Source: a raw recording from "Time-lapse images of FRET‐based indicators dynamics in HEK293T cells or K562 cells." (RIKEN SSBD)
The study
Clustered protocadherins are cell-surface adhesion proteins involved in neuronal self-recognition. The collection tests FRET indicators of their binding between cells, comparing original with optimized linkers and matched with mismatched pairs.

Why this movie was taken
It is one of several recordings of the matched γB2-γB2 pair with optimized linkers. Two separately transfected populations of live human HEK293T cells were mixed and imaged 24 h later: one carries mouse γB2 with mTurquoise2 (donor) in EC1, the other γB2 with Venus (acceptor) in EC5; both lack the intracellular domain. Top, cyan: donor, 405 nm excitation. Bottom, yellow: acceptor excited directly at 515 nm, not a FRET channel. Both panels show the same 27.6 x 7.2 µm field. One confocal plane, 60x; 60 frames about 1.04 s apart, 0 to 61.6 s. Between frames 10 (9.3 s) and 11 (10.4 s), a 515 nm pulse was aimed at a 2.8 µm circle (not drawn), centred about 34% from left and 27% from top of each panel. Lightly smoothed, enlarged to 0.046 µm per pixel; fixed contrast per channel, no drift or fading correction; brightest acceptor pixels saturate. Temperature unknown.

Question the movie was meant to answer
How do donor and acceptor signals at the contact compare before and after the pulse, inside and outside the targeted circle?

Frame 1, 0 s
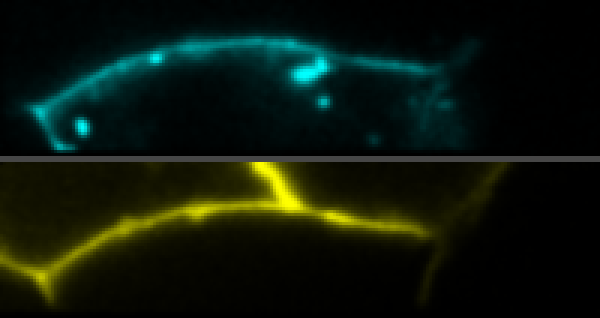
Two sets of HEK293T cells are holding γB2 protocadherin along a shared border. The donor cell lies below the arched contact, with γB2-mTurquoise2 lining its upper membrane. γB2-Venus traces the same arc from the opposing side, where two acceptor cells appear to meet the donor cell. Their mutual border, rising from the arc, is brighter in Venus, probably because both membranes carry it, and has no matching donor line, so mTurquoise2 there is not simply Venus leaking through.

In structural studies, clustered protocadherins bind the same isoform antiparallel, EC1 to EC4 and EC2 to EC3, with calcium stiffening the ectodomains. Such pairing should bring EC1-mTurquoise2 near EC5-Venus, letting the donor pass energy to the acceptor and dimming it. Without the intracellular domain, contact enrichment would rest mainly on the extracellular and membrane regions.

Bright donor spots inside the cell lack obvious Venus partners, so they are probably γB2 in secretory or endocytic compartments rather than internalised trans pairs.

The coming pulse is aimed at the left-central arc. If it destroys Venus there, donors that were losing energy should brighten locally, while the rest of the contact serves as reference. For now, both proteins share the contact, but overlap at this resolution does not prove binding or FRET.

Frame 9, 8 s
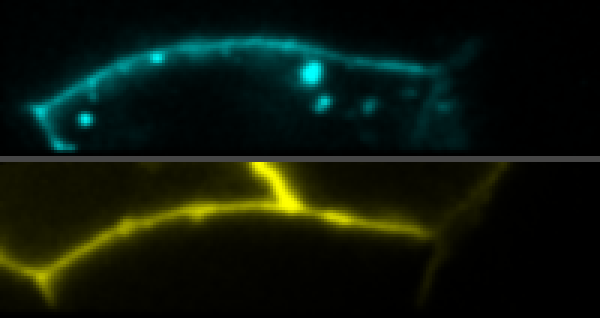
In the eight seconds before the pulse, the adhesive contact holds steady while the donor cell keeps moving γB2-mTurquoise2 through its interior. Both proteins keep the same arc and roughly the same brightness, so there is a steady baseline for comparison.

Beneath the contact, a donor-bearing compartment appears at about 4 s near the membrane, right of the large bright body, then moves inward about 1.8 µm by 8 s. That speed, about 0.4 µm/s, fits motor-driven transport, probably along microtubules. It may be an endosome leaving the surface, but it could also have entered the focal plane, and no budding is visible. The large body stays elongated until about 5 s, then rounds up, perhaps by changing shape, losing a lobe or turning.

These compartments still show no Venus partner. Such traffic can change local donor signal without FRET; the bright spot on the contact just left of the target stays put.

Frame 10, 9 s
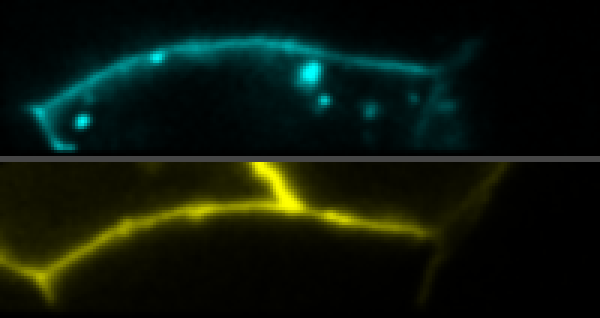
The contact is unchanged in this last frame before the pulse: γB2-mTurquoise2 and γB2-Venus still line the arc at about their earlier brightness, including the stretch to be targeted. Nine seconds of imaging have cost only about 5% of the Venus, gradually, so an abrupt local drop in the next frame would point to the pulse rather than to fading.

Inside the donor cell, γB2 compartments make only short shifts. The round one near the left corner moves about 0.2 µm, which could be local jostling or a short transport step. Just above it, a small donor thickening on the membrane dims, leaving a faint tail beneath; it has already brightened and dimmed once, at about 5–6 s. A vesicle may have left the focal plane or its γB2 may have spread along the membrane, but one frame cannot tell these apart. This lies well outside the target and has no visible Venus counterpart, so it gives no reason to infer a change in trans binding.

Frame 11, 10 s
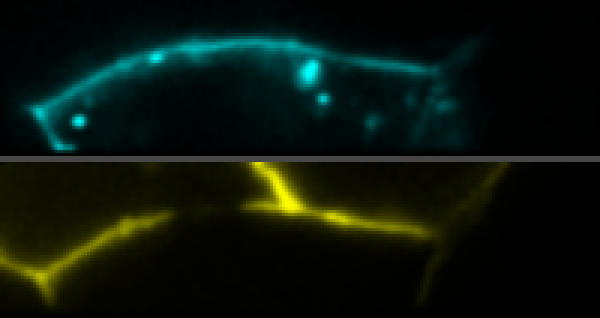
The pulse has bleached Venus on the targeted stretch of the contact, removing the energy acceptor while probably leaving the γB2 proteins in place. The γB2-Venus line falls to about a tenth of its brightness over nearly 3 µm, close to the size of the target, yet γB2-mTurquoise2 stays continuous across the gap, so the membranes have not visibly separated there. The faint Venus haze of the adjoining acceptor cell falls by about half beside the target, while the arc beyond it loses only some 5–10%.

Within the gap, mTurquoise2 brightens at once by about a fifth. The untargeted contact changes by less than 5%, and the gap's margins, which lost only part of their Venus, gain about a tenth. This is what relief of energy transfer between matched γB2 should look like, and no compartment arrives there to explain it. It is not yet proof: strong light at the yellow-protein wavelength can by itself brighten CFP by 10–15% in cells [PMC3072413], and mTurquoise2 has not been tested here.

The gap's edges remain fairly sharp, so little unbleached γB2-Venus has moved in. One second is too short to tell trans-bound, immobile protein from ordinary slow membrane diffusion. Elsewhere, the inward-moving donor compartment covers another 0.5 µm.

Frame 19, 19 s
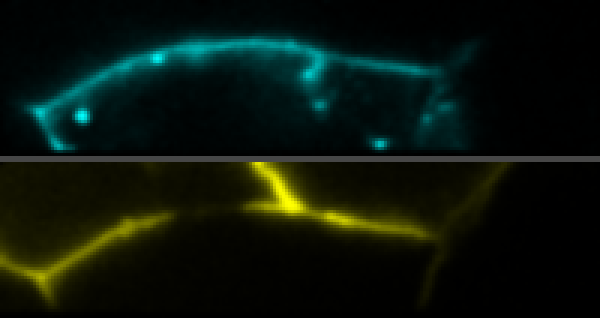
ΓB2-Venus is barely refilling the bleached stretch, so little unbleached protein has slid in from either side over nine seconds. Allowing for fading, the gap's centre has risen only from about 11% to 14% of its earlier Venus, and the gap is still about 3 µm wide with recognisable edges. In HEK293 contacts, the more mobile LI-cadherin (about 0.12 µm²/s) refills fully within a few minutes [PMC3478510], so a clear start would be expected by now if γB2 moved like that. γB2 is probably slowed here, perhaps by trans pairing and by ordered arrays like the zigzag that γB4 lacking its intracellular domain forms between HEK293 cells [PMC11830823]. Crowding could contribute. γB2-mTurquoise2 in the gap stays about a fifth above its pre-pulse level, with no further rise.

The donor cell meanwhile reshapes its large γB2 compartment. It stretches toward the contact, becomes hooked, and by 18–19 s appears joined to the membrane by a curved stalk while its body dims. A tubulating endosome or a carrier fusing with the surface could look like this, but direction of transfer and true continuity are unresolved. It lies well outside the target and lacks a Venus counterpart. The fainter compartment keeps travelling inward at about 0.4 µm/s until 12–13 s, probably by motor transport, then stalls.

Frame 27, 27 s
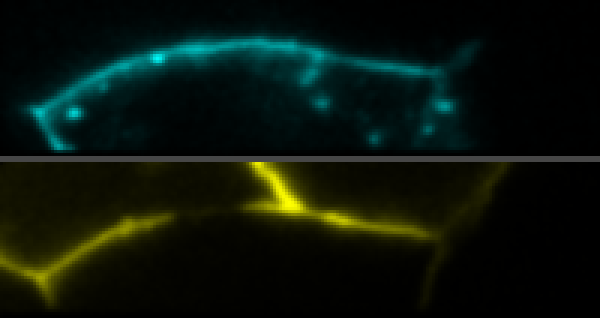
The donor cell appears to split a γB2-bearing compartment near the left corner. The round body elongates toward the contact at 22–23 s; by 24 s a small spot has separated and runs about 1 µm toward and along the membrane, fastest as it leaves, before slowing just beneath it by 26–27 s. The parent body barely dims at the split itself and loses about a tenth of its brightness mostly by 27 s, so a drift out of focus is as likely a reason as lost cargo. This is probably an endosome releasing a motor-driven recycling carrier, but two touching vesicles parting would look similar, and no fusion with the membrane is visible.

The hooked compartment stays linked to the contact but its body dims, so γB2 may be dispersing or leaving focus.

Meanwhile γB2-Venus remains nearly absent from the bleached stretch about 17 s after the pulse, strengthening the case for low mobility. γB2-mTurquoise2 still spans it, holding about a fifth above its pre-pulse level, as expected if the lost acceptor has not been replaced. The splitting compartment lies outside the target, so its traffic does not bear on the FRET comparison.

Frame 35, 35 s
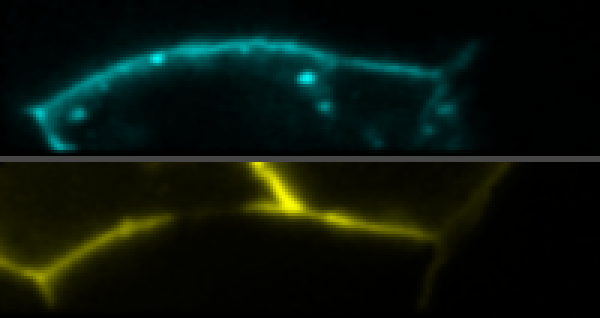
The donor cell gathers the hooked γB2 compartment into a compact body and draws it clear of the contact. At 28 s it is still a dim stalk hanging from the membrane. By 30 s, bright γB2-mTurquoise2 is concentrated at the stalk's inner end, the remaining link then thins, and by 35 s no link can be made out and the body sits apart, about 1.3 µm inside. This weakens my earlier suggestions of fusion or dispersal. A membrane tubule may have retracted, pinched off into an endosome, or simply left the focal plane; the rapid brightening could also mean that a vesicle turned or moved into focus. It has no visible Venus partner, so it gives no sign of carrying trans pairs inward.

γB2-Venus still has not visibly refilled the bleached stretch some 25 s after the pulse, so the bleached γB2 is exchanging very little with its neighbours. γB2-mTurquoise2 there is still about a fifth above its pre-pulse level. From about 33 s a small donor spot appears just under the contact at the gap's right margin, where trafficking could complicate local donor measurements.

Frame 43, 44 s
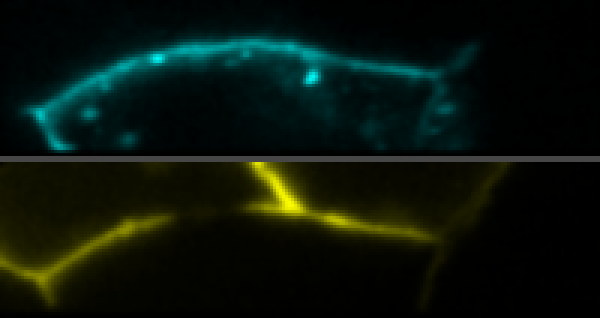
The donor cell's compact γB2 compartment is again tied to the contact: a thin γB2-mTurquoise2 stalk shows between them from about 38 s and persists to 44 s. The link was out of sight for only two or three seconds, so the tubule had most likely just left focus, although a fresh attachment or an overlapping vesicle is also possible. The body stays about a micrometre inside, so there is no sign that it is emptying into the membrane.

Near the left corner, another compartment moves about 0.7 µm inward, mostly between 35 and 38 s, is brightest at about 40 s and then dims by roughly a third to 44 s, while a neighbour below it grows clearer. Both are probably moving through the focal plane, since no division or fusion is visible.

Some 34 s after the pulse, γB2-Venus still has not clearly refilled the bleached stretch, which favours a largely immobile pool. γB2-mTurquoise2 still spans it and remains nearly a fifth above its pre-pulse level, but small donor vesicles now lie just beneath its right part and should be excluded from the FRET measurement.

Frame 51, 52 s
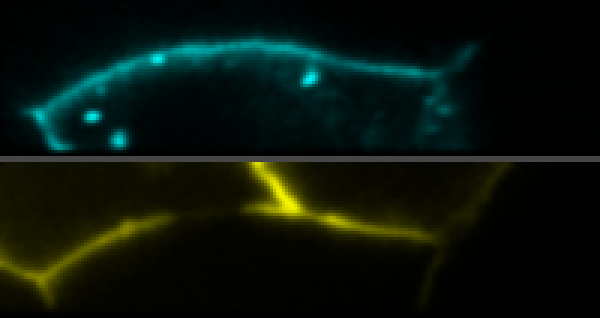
The donor cell shuffles γB2 compartments while the contact stays put. Near the left corner, the compartment that had dimmed by 44 s is bright again by 45 s, almost where it faded. This fits a vesicle passing out of focus and back better than one losing its γB2. Its lower neighbour shifts about 0.4 µm toward the corner and brightens severalfold, especially after 49 s, as if also moving into the imaged plane. At roughly 0.05 µm/s, its net movement could be local jostling or slow, interrupted transport.

Beneath the bleached stretch, the small donor vesicles fade by about 48 s, leaving γB2-mTurquoise2 there easier to measure; it is still nearly a fifth above its pre-pulse level. Elsewhere, the stalked compartment remains about a micrometre inside.

Some 42 s after the pulse, γB2-Venus still has not clearly refilled the gap, which supports a largely immobile contact pool. The nearly empty stretch is still just under 3 µm, neither shrinking from its edges nor spreading.

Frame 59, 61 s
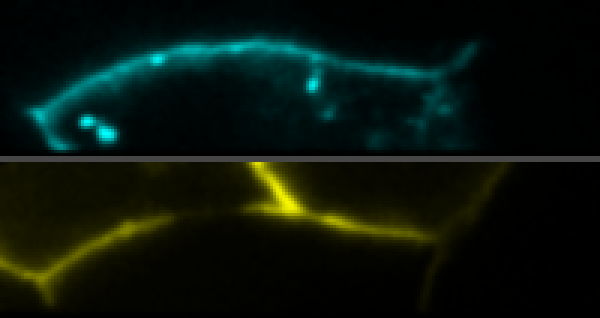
The donor cell brings small γB2-mTurquoise2 carriers up to the contact. One beneath the right part of the bleached stretch is visible from 53 s and merges with the membrane line by 57–58 s; by 60–61 s a brighter patch lies about 0.7 µm farther along, at the gap's right end, as if the carrier or its γB2 had slid there. Another, left of the target, merges with the line by 56–57 s. Both could be docking or fusing carriers, but simple overlap remains possible. Either way, the late donor patch at the gap's right end is probably traffic, not FRET relief.

Near the left corner, two compartments close from about 1.6 to 1.0 µm apart and touch by 60–61 s, with a faint bridge. They may be endosomes tethering or fusing, though they stay distinct. The stalked body fades at 53 s, loops, then is compact again by 60 s while its stalk persists, favouring a tethered tubule moving through focus.

Some 50 s after the pulse, γB2-Venus still barely refills the gap, so the contact pool is largely immobile on this timescale. γB2-mTurquoise2 across the gap remains nearly a fifth above its pre-pulse level, whereas the untargeted contact is within about 5% of its own, as expected for FRET that stays relieved.

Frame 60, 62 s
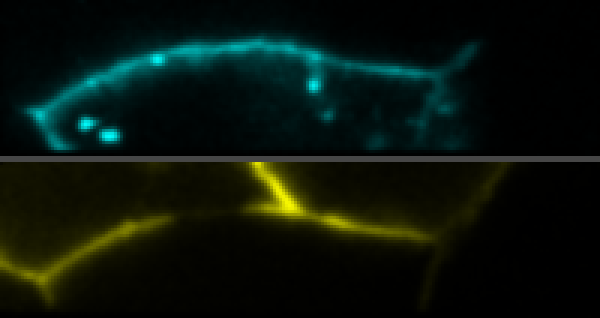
The donor cell's two γB2 compartments near the left corner part again: the faint bridge between them is lost and a dark gap opens, although their centres separate by less than 0.2 µm. Brief contact or optical overlap now fits better than endosome fusion. On the nearby contact, well left of the target, a small γB2-mTurquoise2 spot appears, about where one flickered at 5 and 8 s, perhaps a carrier arriving or entering focus. The donor patch at the bleached stretch's right end becomes less distinct, as if its γB2 has spread or a vesicle has moved; one frame cannot tell.

γB2-Venus remains depleted about 51 s after the pulse, while γB2-mTurquoise2 spans the gap. Most contact γB2-Venus is therefore poorly exchanged, but that alone does not prove trans binding.

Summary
A donor cell and two apparent acceptor cells share an arched contact lined by γB2-mTurquoise2 and γB2-Venus. Known matched protocadherin pairing (EC1 to EC4, EC2 to EC3 [PMC5106212]) would bring these tags close enough for FRET. Both proteins stayed in place through 9.3 s, giving a stable baseline. At 10.4 s, the pulse had cut Venus to about a tenth over nearly 3 µm, and mTurquoise2 across that stretch had brightened by about a fifth. The gap barely refilled by 61.6 s, and the donor stayed bright. Most γB2-Venus there therefore exchanges poorly with its neighbours. Trans binding and lattice assembly could hold it, but crowding or limited supply are not excluded.

The donor cell meanwhile kept moving γB2 compartments. One near the left corner appeared to split at 22–24 s. Another became hooked by 18–19 s, compact by 30–35 s, and was again seen on a stalk from about 38 s. Small carriers reached the contact at 56–58 s. None had a visible Venus partner, so the movie gives no sign that trans pairs were internalised.

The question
The movie answers this clearly for the two signals, less so for their cause. Inside the target, Venus drops to about 10–13% between 9.3 and 10.4 s and, allowing for fading, is still near 15% at 61.6 s. Outside, it loses about 6% with the pulse and about a fifth by the end. Donor inside rises about 20% in one frame, ten times its pre-pulse scatter, and stays 17–20% up when the slowly drifting contact is followed; outside it stays within about 5%. The margins, with partial Venus loss, gain about a tenth. This is the pattern of FRET relief and would correspond to an apparent efficiency near 17%. Three companion recordings of this pair show the same step, 23–52% inside against at most 3% outside; two of the γB2γA3 chimera pair show 14% and 19%. One alternative remains: strong light at the yellow-protein wavelength can raise CFP by 10–15% without any acceptor [PMC3072413]. The same pulse on donor-only contacts and on a mismatched pair would settle it.

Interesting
1. A bright γB2-mTurquoise2 spot on the contact, near the gap's left margin, stays put for the whole minute without a matching Venus peak. Venus around it fell by about a quarter, yet the spot brightened only 2–3%, so much of its donor may face no acceptor. It could be a same-cell cluster or a docked vesicle. I am confident it persists, but not what it is. Total internal reflection imaging cannot reach this side contact easily, so surface-only labelling or correlative electron microscopy would be better.

2. The stalked donor compartment repeatedly meets the contact close to where the two acceptor cells join, and where Venus is locally weak. This may be a tubule tethered at a favoured trafficking site. Confidence is moderate for the association, low for continuity. Volume imaging with endosome and membrane markers, with dynamin inhibited, would test it.

3. Venus hardly exchanges across the gap for 51 s, although LI-cadherin in HEK293 contacts refills fully within minutes [PMC3478510]. I am confident of this, but not that trans binding causes it; γB4 lacking its intracellular domain does build ordered arrays between cells [PMC11830823]. Bleaching γB2-Venus at contact-free membrane, in mismatched pairs, and in binding or lattice mutants would separate adhesion from general slow diffusion.

